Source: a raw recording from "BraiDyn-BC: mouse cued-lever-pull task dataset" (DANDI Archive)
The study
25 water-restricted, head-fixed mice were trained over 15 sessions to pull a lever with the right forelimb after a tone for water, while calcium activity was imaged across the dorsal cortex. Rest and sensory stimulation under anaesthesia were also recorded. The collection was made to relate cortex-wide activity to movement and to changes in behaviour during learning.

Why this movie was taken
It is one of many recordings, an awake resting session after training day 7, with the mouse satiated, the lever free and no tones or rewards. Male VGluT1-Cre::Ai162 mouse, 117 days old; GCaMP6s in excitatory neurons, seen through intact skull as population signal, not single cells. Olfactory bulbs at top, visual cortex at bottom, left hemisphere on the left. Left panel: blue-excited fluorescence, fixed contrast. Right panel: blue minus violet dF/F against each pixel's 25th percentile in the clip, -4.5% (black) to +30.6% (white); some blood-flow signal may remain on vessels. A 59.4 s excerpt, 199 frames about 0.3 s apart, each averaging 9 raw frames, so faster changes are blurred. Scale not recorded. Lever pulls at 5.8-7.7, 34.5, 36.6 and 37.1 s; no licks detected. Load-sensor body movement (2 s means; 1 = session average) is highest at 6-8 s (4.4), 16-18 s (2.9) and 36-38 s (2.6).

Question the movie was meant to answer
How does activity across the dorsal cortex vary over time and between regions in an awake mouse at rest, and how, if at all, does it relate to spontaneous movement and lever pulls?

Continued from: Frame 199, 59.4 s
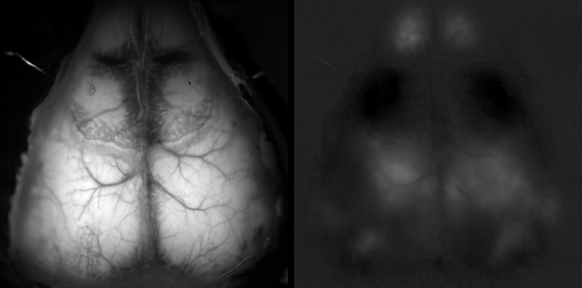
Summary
Excitatory neurons of the dorsal cortex work as coupled regional networks. Shared inputs, probably thalamic and neuromodulatory, and callosal links can unite them, while local or lateralised drive can separate them. GCaMP6s reports their pooled calcium, with some possible blood-flow signal. From near quiet at 0.0 s, the cortex produced about 15 broad bilateral bursts, one every 4 s on average (peaks at 1.5, 5.4, 15.0, 23.7, 27.0, 28.8, 29.4, 31.5, 34.2, 40.2, 43.2, 46.5, 49.2, 51.0 and 55.5 s). Most arose within a frame or two and faded within about a second, often with central parietal or medial somatosensory cortex weak.

Other activity was regional: brief frontal-lateral volleys (21.0, 25.8, 39.3, 45.0, 48.0, 52.8, 53.7, 58.2 s), visual cortex with the olfactory bulbs (12.0 s, and at 2.7 s the largest visual response of the clip, about 30%), and paired central patches (7.2, 17.7, 37.5, 59.4 s). Areas often dipped below baseline after activity (32.1, 41.4, 50.7, 52.2 s), through reduced firing or haemoglobin absorption. Hemispheres usually matched, but not always (25.2, 46.2 s). Largely bilateral ongoing activity is known from other awake mice (PMC6510533).

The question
The movie answers this partly. Resting activity varies within a fraction of a second and between regions, from quiet (0.0 s) to cortex-wide bursts (31.5, 46.5 s) and regional patterns (45.0, 59.4 s). The clearest movement relation is in the central patches: their 2 s averages follow body movement (correlation about 0.7), frontal cortex does not (about 0), and the bulbs follow it more loosely. The central relation also holds in four comparison clips, two from other mice at rest and two from this mouse during the task (0.6 to 0.9). Around movement, with or without a pull, central, bulb and visual activity came with an anterolateral frontal dip (8.7, 17.7, 35.4, 38.1 s). A similar pattern at 59.4 s, with little listed movement, shows that the link is not exclusive.

Bursts are not tied to pulls. Two came just before a pull (5.1 and 34.2 s), but with one every 4 s this could be chance, and most occurred away from pulls. With few pulls, 2 s movement averages and no face or pupil measure, cause and order remain unresolved.

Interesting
1. Bursts rise and collapse abruptly and repeat. Frontal transients shorter than a second occurred 23 times here, never in the two clips of other mice at rest, and 1 and 8 times in two task clips of this mouse, so they may depend on the individual and its state. They could be arousal-linked or drowsy, slow-wave-like volleys, or interictal-like events. Such events in some other GCaMP6 lines are also brief, bilateral, above 10% and about 0.1 to 0.5 per second, but are usually weak in visual cortex (PMC5604087), unlike most bursts here. Ai162 was not among the lines tabulated there. The pattern is clear; its cause is uncertain. Faster imaging with electrocorticography, pupil and face video would separate these.

2. The olfactory bulbs take little part in bursts, rising slightly in some (27.0, 49.2 s) and staying flat or low in others (15.0, 40.2 s). They are instead raised with visual activity (3.0, 12.0, 17.7 s) and around movement. This could mark a sniffing-related brain state. Confidence is moderate for the pairing and low for sniffing. Recording respiration would test it, with haemodynamic controls.

3. A probable primary visual core sometimes drops out while surrounding cortex fires (29.4 s) or lags its surround (54.6 s), yet it joins the strongest bursts fully (40.2, 46.5, 49.2, 51.0 s). Higher visual areas may receive different internal drive, or the core may need time to recover. Confidence is moderate, as vessels may contribute. Retinotopic mapping and two-photon imaging of both areas would test it.

